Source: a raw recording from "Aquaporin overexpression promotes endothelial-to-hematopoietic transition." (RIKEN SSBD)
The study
The authors ask whether water entry through the channel aquaporin-1 (AQP1) affects endothelial cell rounding and entry into the circulation. Quail (Coturnix japonica) embryos were electroporated with AQP1-mRFP, mutant AQP1(R196H)-mRFP, or membrane-targeted mRFP-CAAX as control, and vitelline (yolk sac) arteries were filmed at embryonic day 4.

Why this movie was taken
It is the mRFP-CAAX control, the only condition included here. Single-plane camera recording of a living embryo, inferred to be widefield mRFP fluorescence (filter not recorded). Both panels show the same field, 5.3 mm wide, 10.4 µm per pixel. Left: raw intensity, fixed contrast; vessels are dark, presumably because blood absorbs light, and any mRFP-labelled cell would be a bright spot. Right: each pixel's change from its mean over the excerpt, lightly smoothed; mid-grey is no change, black -5.8%, white +5.8%. It shows unlabelled blood and tissue movement plus noise, and is not a second label. First 120 of 1,200 frames, unbinned and unregistered; 60 ms exposure. If streamed continuously, about 0.06 s per frame and 7.1 s in all (inferred; the archive's 6 min per frame appears to belong to another series). No stimulus recorded; temperature unknown.

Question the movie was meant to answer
Are mRFP-labelled cells seen circulating in the vitelline arteries of a control embryo?

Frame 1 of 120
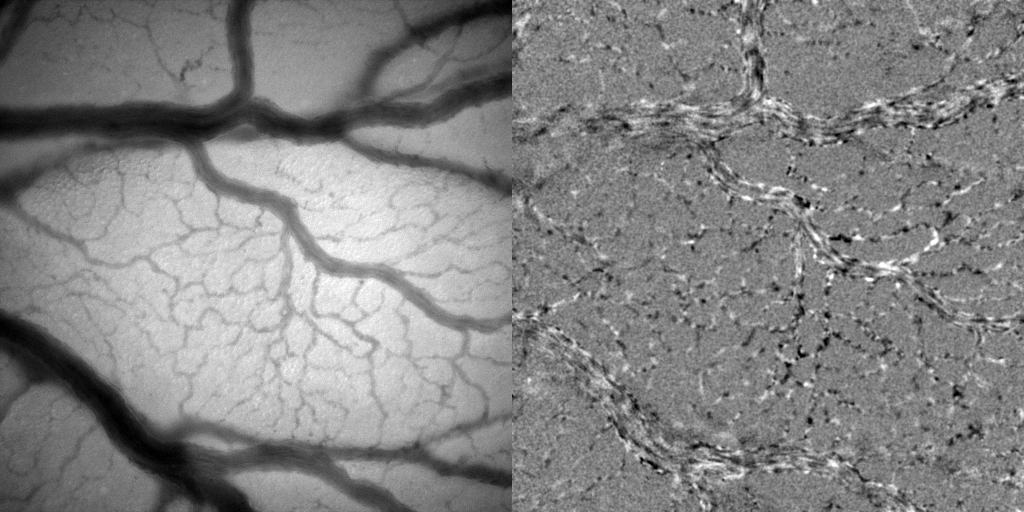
The quail yolk sac is running a working circulation at embryonic day 4. Vitelline trunks branch into a fine capillary mesh over the yolk, where the embryo takes up nutrients and, at this age, much of its oxygen. In avian embryos generally, the heart drives nucleated red cells out through vitelline arteries and back through veins; one frame cannot tell me which trunk is which. Endothelial cells line these vessels, and some can round up, detach and enter the blood. The study asks whether water entering through AQP1 promotes that step. Here endothelium would carry only membrane-targeted mRFP-CAAX, which adds no water channel, so this embryo gives the baseline for labelled cells in the stream.

Blood fills both trunks and mesh, darkening them against the tissue. Its distribution already departs from the excerpt average almost only inside vessels: as lengthwise streaks in the trunks, probably uneven red-cell density drawn out along the flow, and as beads in the capillaries, probably red-cell clusters alternating with plasma gaps. The network therefore appears perfused, though speed and direction need later frames. No discrete mRFP-bright cell stands out in the lumens, but a single cell would span only about one pixel, so a dim one could be missed.

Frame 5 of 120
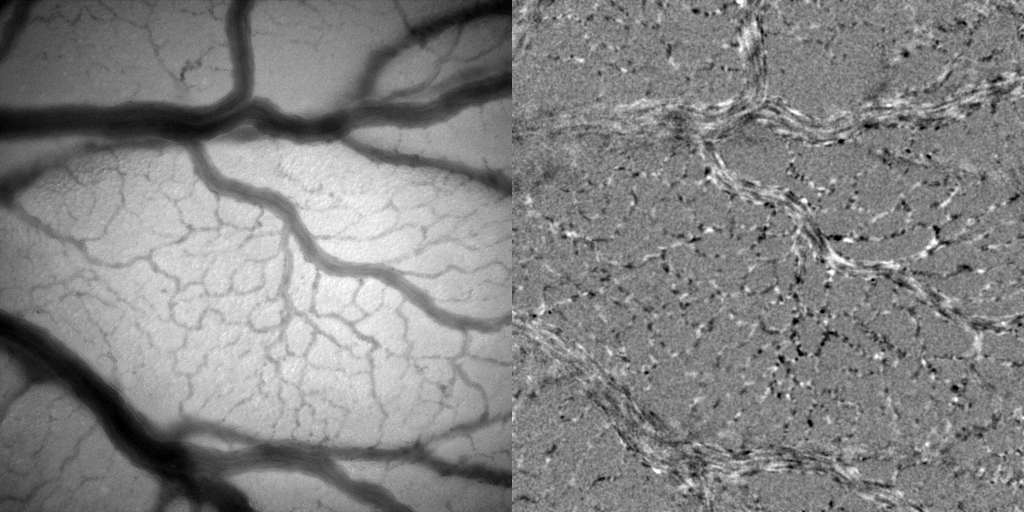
Blood is draining through these vessels. It gathers from the slanting side vessel, the vessel joining from above and the outer branches into the upper trunk, and the lower trunk collects from its own branches the same way. A dense clump, probably packed red cells, sits at the mouth of the side vessel, then shifts into the trunk over successive frames. Red-cell streaks in the branches advance by roughly 0.1 mm per frame, or about 1.5 to 2 mm/s if the inferred timing holds. Converging flow is what a vein does, so these sharply focused trunks are probably vitelline veins carrying blood back from the yolk, although the study set out to film arteries.

Streaks in the upper trunk also become longer and finer, perhaps because a heartbeat speeds the red cells and smears them within each exposure, but one short interval cannot establish a pulse. In the mesh, some beads change position while others barely move, so capillary perfusion is slower and uneven. No mRFP-labelled cell is distinguishable in the stream.

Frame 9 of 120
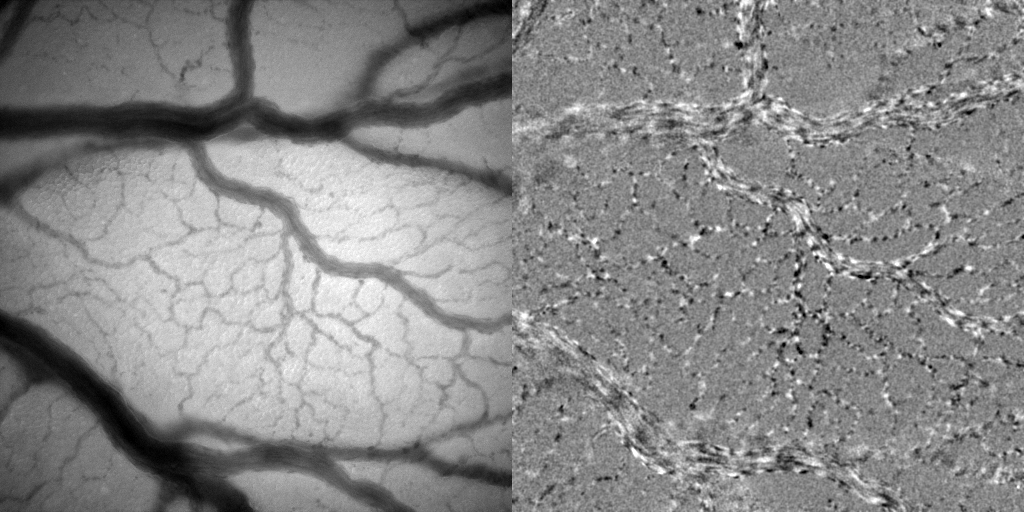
The draining trunks keep streaming while the capillary bed feeding them loses speed, so the pulse is fading first on the supply side. In the vessel joining the upper trunk from above, red cells pass their fastest point and slow from about 0.16 to 0.11 mm per frame, and their streaks shorten; the side vessel and the lower trunk's outer branch hold near 0.09 mm per frame. In the mesh, smooth lines break into beads, and a small feeding vessel that leaves a deeper, blurred trunk loses much of its speed as it carries blood into the network. Because it carries blood away from that deeper vessel, the deeper vessel is probably an artery.

A feeding vessel that slows steadily after a surge fits an arterial pulse running off between heartbeats, while the veins are buffered by the bed in between. A second surge is needed to confirm a cycle. No mRFP-labelled cell stands out.

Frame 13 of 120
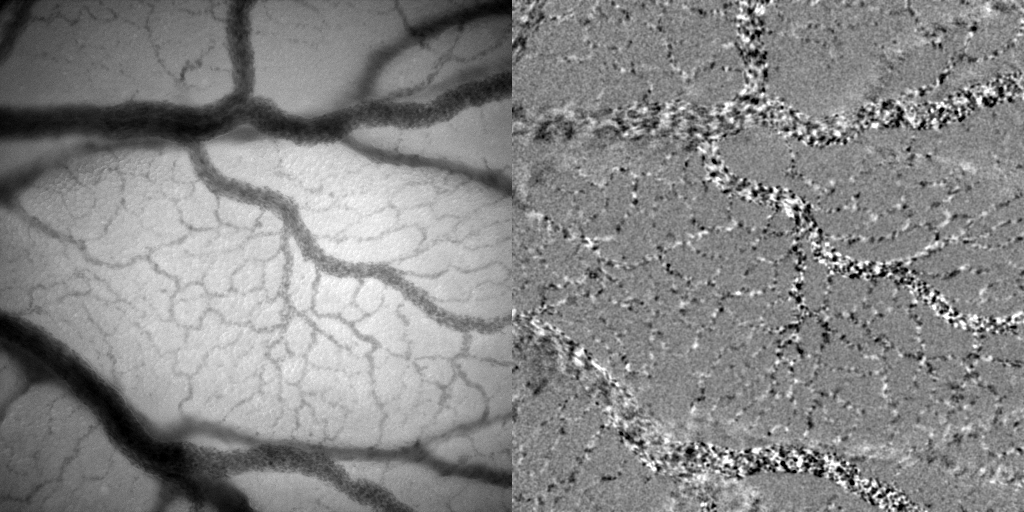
Venous return stops and briefly runs backward. Blood in both trunks and the side vessel slows through frames 10 and 11, is almost still by frame 12, and at frame 13 red-cell groups have moved back upstream. The backward step is about 60 µm in the upper trunk near where it leaves the field, 30 to 40 µm in the lower trunk and side vessel, and about zero in the outer branches, where the grain pattern is nearly unchanged. A push arriving from the downstream, heart end and fading along the vein would do this, so the cause is probably atrial or sinus venosus contraction at the end of diastole.

The whole network does not stop with it. The small feeding vessel from the deeper artery still moves blood into the mesh at about 30 µm per frame, so arterial pressure has run down but not vanished. The slow part of the cycle already lasts longer than a beat usually would in a warm avian embryo (in chick, about 160 to 300 beats per minute; PMC7472362), so this heart may be slow, perhaps cooled, or the inferred timing wrong. The near-stop gives the best view so far of individual cells, yet none is distinctly mRFP-bright; the pale grains fit plasma gaps.

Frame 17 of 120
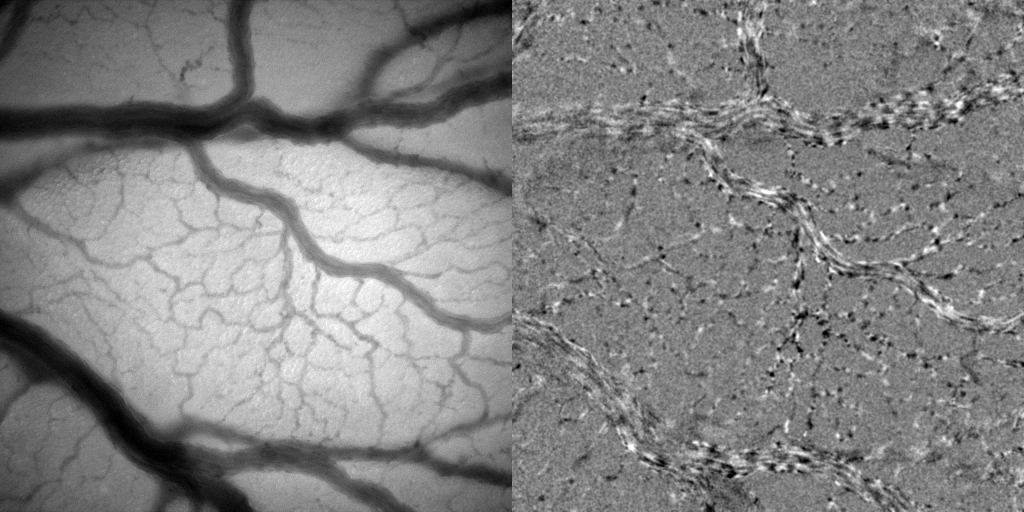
Blood surges toward the heart again, supporting a repeating heartbeat as the driver. Red-cell groups in the veins stay still at frame 14, move at about half speed by frame 15 and reach full speed by frame 16, smearing into long lengthwise streaks. Stopping took about as few frames as restarting, so the veins behave as if briefly held up and released: once atrial contraction ends, blood can probably enter the heart again.

The supply side accelerates at nearly the same moment. Mesh vessels merge from beads into faint lines, as expected if ventricular ejection follows atrial contraction, whereas small tributaries of the side vessel stay more beaded at frame 17 because blood there has crossed more of the mesh and moves more slowly. Large veins restart together at this frame rate. The beat period awaits the next pause. No mRFP-labelled cell is distinguishable, and faster flow now makes a dim one harder to detect.

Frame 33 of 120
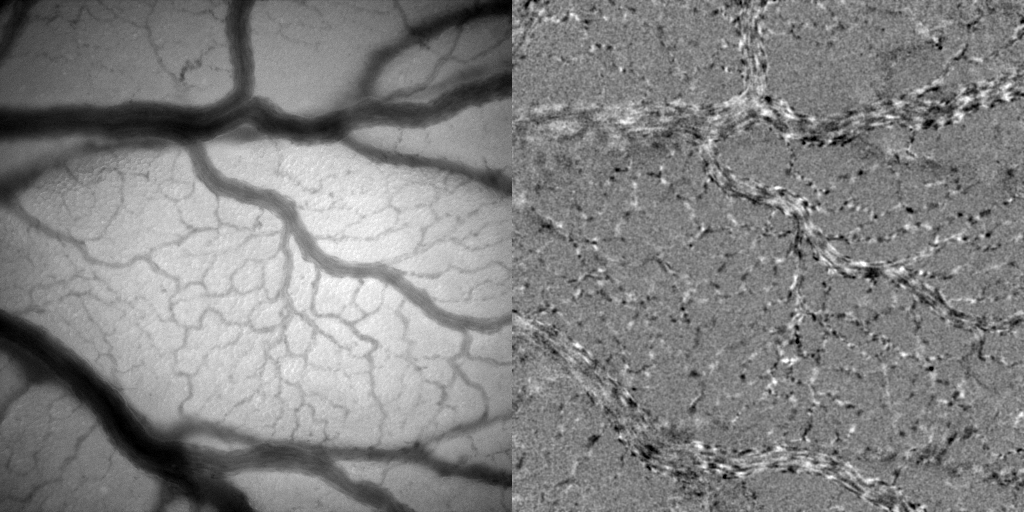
The heart has completed a full cycle, confirming a rhythmic pulse. Blood streams through the veins at a fairly steady speed until frame 26 or 27, then stops within about two frames. By frames 28 to 30 it appears as sharp grains that again slip backward, most in the trunks near their downstream end and hardly at all in the outer branches. By frame 31 all are moving toward the heart, and parts of the mesh have smoothed by frame 33. Onset to onset is therefore about 16 frames, roughly 1 s or 60 beats per minute.

This is well below the rate usual in warm avian embryos. A 60 ms exposure makes a much shorter frame interval unlikely, so slow beating, perhaps from cooling, now seems likelier than a timing error. At frame 30, grains in the lower trunk's outer branch look slightly drawn out while those in the side vessel remain compact. The side vessel has just rebounded from backflow, so forward flow may resume slightly earlier upstream. No mRFP-labelled cell is distinguishable, even during the pause.

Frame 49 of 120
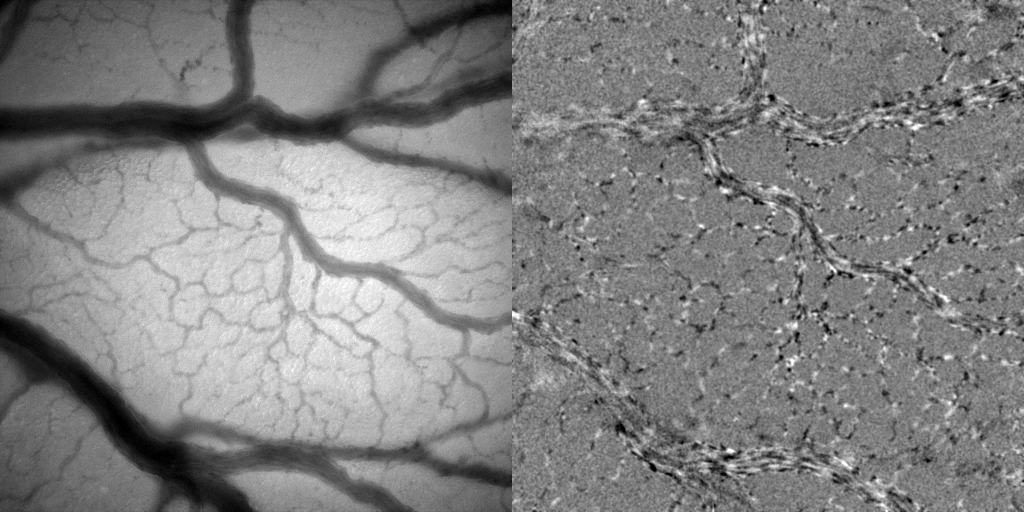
The heart keeps a regular rhythm, and the veins return to the same state after another beat. Blood stays streaked through frame 42, breaks into grains by frame 44, slips backward at frames 45 and 46, and streams again from frame 47 or 48. Pauses near frames 13, 29 and 46 fit the roughly 1 s period, and neither vessel calibre nor branching visibly changes.

The two sides of the circulation can also be told apart. Both main trunks, the side vessel and its downward twig collect blood from the mesh and turn grainy together, so they are venous. The dark neighbouring vessels that never turn grainy, including one running beside the lower trunk's branches, are blurred and lie out of focus, probably deeper; small vessels leave them and carry blood into the mesh, which makes them arterial. Near-stop flow is usually taken as an arterial sign, but here it marks the veins, probably because atrial contraction halts their outflow. No mRFP-labelled cell is distinguishable: the pale grains fill the lumens alongside dark ones, as plasma gaps would.

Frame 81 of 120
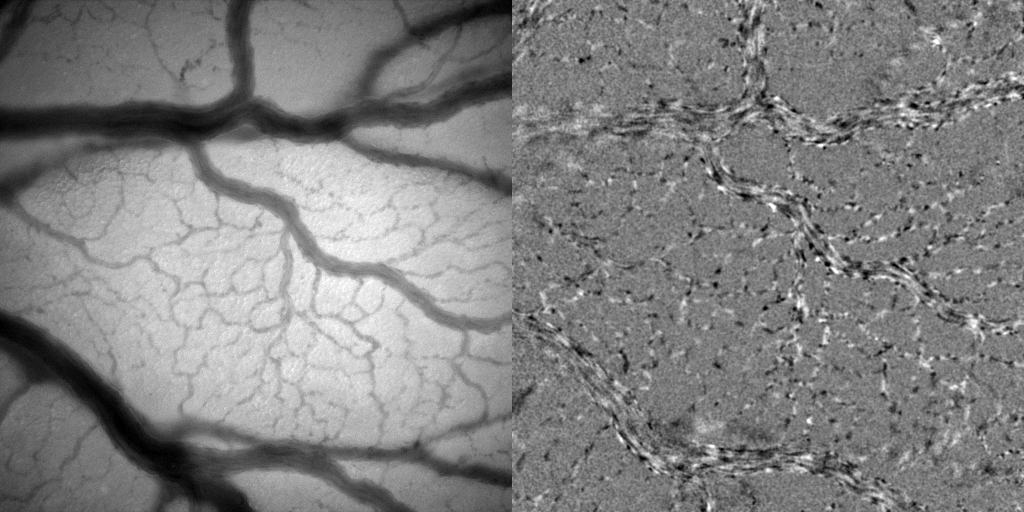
The heart keeps the same slow rhythm, and the circulation has not drifted over about two more beats. Veins stop at frames 61 to 62 and again at 77 to 79, so pauses recur about every 16 frames, or 1 s. Each includes a backward slip, largest in the trunks near their downstream end and absent in the outer branches. Blood streams for most of each beat, slows around frame 76, and is moving fast again by frame 81. Vessel calibre and branching look unchanged.

At frame 79 red-cell groups are already slightly drawn out in the lower trunk's outer branch but still compact in the side vessel. This matches frame 30, though the difference is about one cell diameter of movement.

The mesh follows the arterial pulse: many capillaries are faint lines near frames 67 to 69, soon after the surge, and beaded by 75, as blood slows through the rest of the beat. A pale patch holds just inside the side vessel's mouth through the pause; at roughly 0.1 mm it is probably a plasma pocket. No mRFP-labelled cell is distinguishable.

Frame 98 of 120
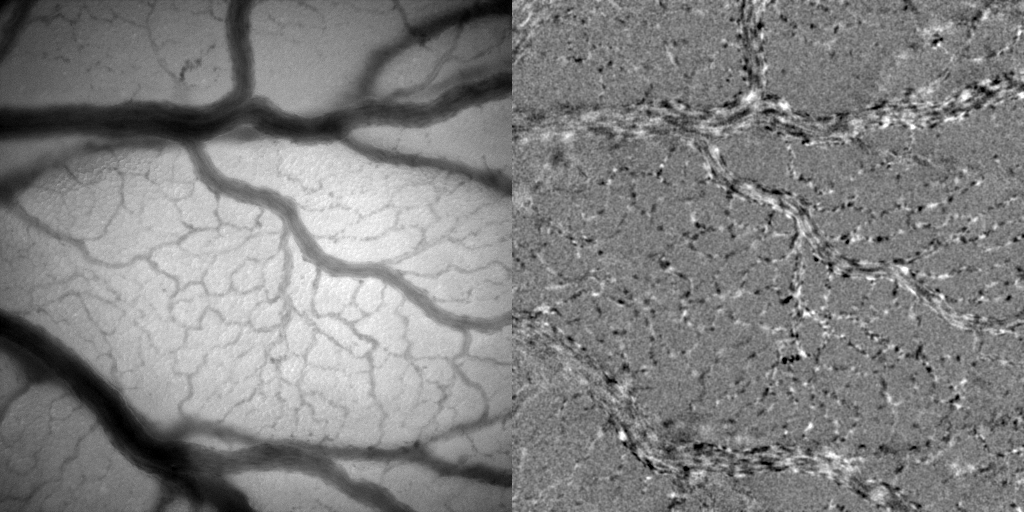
The heart completes another beat at the same slow rhythm, but a few capillaries seem to have stalled locally. Venous blood slows by frame 93, slips slightly backward in both trunks and the side vessel at frames 94 and 95, and streams again by frames 97 to 98, so the roughly 1 s period persists.

Upstream in the mesh that drains through the side vessel's downward twig, a dense clump forms over frames 82 to 86, probably packed red cells. It becomes a short row by frame 92 and stays there after the surge returns; a second clump higher up holds from about frame 92. Red cells have perhaps jammed at narrow branch points, or opposing pressures there nearly balance. Nothing yet shows a lasting blockage.

A pale spot farther down the mesh hardly moves throughout. It is no brighter than the tissue around it, which fits a capillary stretch emptied of red cells. Because raw intensity shows no discrete bright cell there or in the stream, even at the near-stop, no mRFP-labelled cell is distinguishable.

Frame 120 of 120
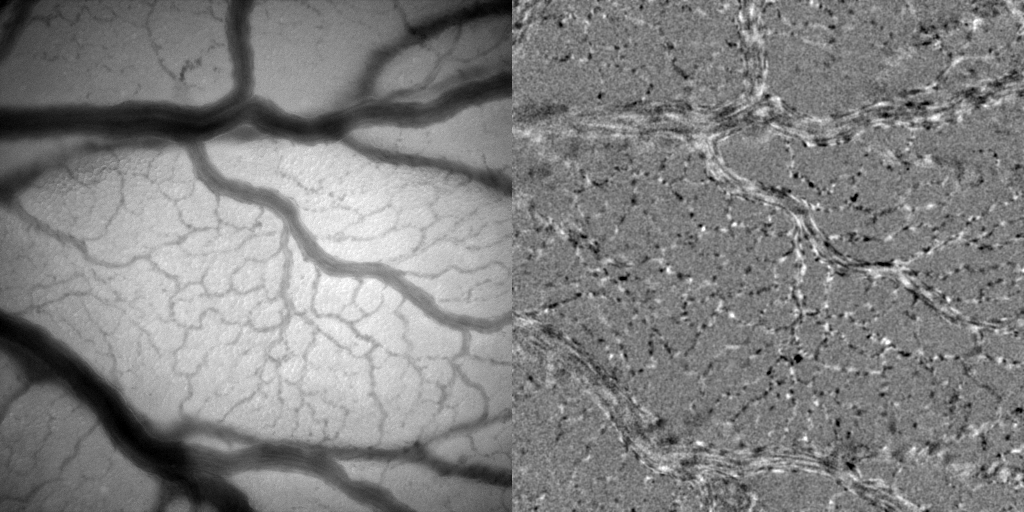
The circulation ends the excerpt as it began, with the heart still beating about once per second. Venous blood nearly stops as sharp grains in both trunks and the side vessel at frames 110 to 112, slipping backward at 111, then moves toward the heart again at frame 113, about 16 frames after the previous pause.

A small vessel between the trunks keeps moving while the side vessel is grainy. Its blood runs out of a deeper, blurred vessel into the mesh, fastest just after each venous pause and slowing through the beat, so it is a feeding arteriole. The trunks and side vessel, which collect from the mesh, are veins.

The red-cell clump upstream of the side vessel's downward twig draws into a compact group by frame 106 and remains at frame 120, about two beats after appearing. Nearby beads rearrange, so any jam is local.

No mRFP-labelled cell is distinguishable in the veins across these seven or so seconds, and the arteries are too blurred to show single cells well. That fits a control baseline, but dim or rare cells could be missed, and without the AQP1 conditions it cannot test the channel's role.

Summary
The embryonic heart drives blood through a yolk sac capillary mesh, where the embryo is known to take up nutrients and oxygen. Both sharply focused trunks, the side vessel and its twig collect blood from the mesh at roughly 0.1 mm per frame, or 1.5 to 2 mm/s, so they are veins. The blurred vessels beside them, probably deeper, feed the mesh through small branches and are arteries.

Venous blood stopped around frames 13, 29, 46, 62, 78, 95 and 111, roughly 16 frames apart. That is about 1 s, or 60 beats per minute, if the inferred timing holds; warm chick embryos run at about 160 to 300 (PMC7472362), so this embryo was perhaps cooled. Each stop lasted about three frames and included a brief backward slip. Restarting took about as few frames as stopping. The feeding arterioles kept moving forward, surged just after each venous stop and slowed through the rest of the beat. This order fits atrial contraction halting venous return, then ventricular ejection. From about frame 86 to 120, a clump of red cells probably lodged locally. Branching stayed the same, with no resolvable change in venous calibre.

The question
No mRFP-labelled cell is distinguishable circulating here. The movie answers the question only partly. The sharp vessels are veins, where a cell released upstream could still pass; the arteries named in the question are out of focus, so the evidence for them is weaker. The best evidence is the seven venous stops, when motion blur is least. No spot then stands out beyond the red-cell grains, whose pale and dark excursions are about equal, as plasma gaps would give. A test with artificial one-cell spots in the lumens at these stops showed that one brighter by about a third of the display range would nearly always be found, while one half as bright would be missed. Seven seconds would also miss rare cells. No labelled endothelium is recognisable in the vessel walls either, so I cannot confirm that this field contained cells able to release label. Without the AQP1 conditions, the channel's role is untested.

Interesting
1. *Venous blood slips backward once per beat.* At all seven stops, red cells step back about 60 µm in the upper trunk near where it leaves the field, 30 to 40 µm in the lower trunk, 20 to 30 µm in the side vessel, and about zero in the outer branches. A pressure pulse from the heart end that fades along the vein would do this, probably atrial or sinus venosus contraction. Sure of the reversal, moderately sure of the cause. Test: film heart and vein together.

2. *Red cells lodge locally.* A clump upstream of the side vessel's downward twig lasts about two beats while nearby beads rearrange. It could be a jam or a point where opposing pressures balance. Persistence is moderately sure, cause unsure. Test: follow the site through all 1,200 frames at higher magnification.

3. *Vessels darken and lighten with each beat.* Arteries darken by about 3% over the first third of the beat after the venous stop, then lighten, as a wider blood column in a pulsing artery would. The lower trunk's lumen changes on a similar rhythm, but vein edges move by less than about 2% and the tissue brightness also cycles slightly, so swelling of the vein is not shown. Sure of the rhythm, unsure of the cause. Test: label plasma, focus on the artery and measure calibre across the beat.

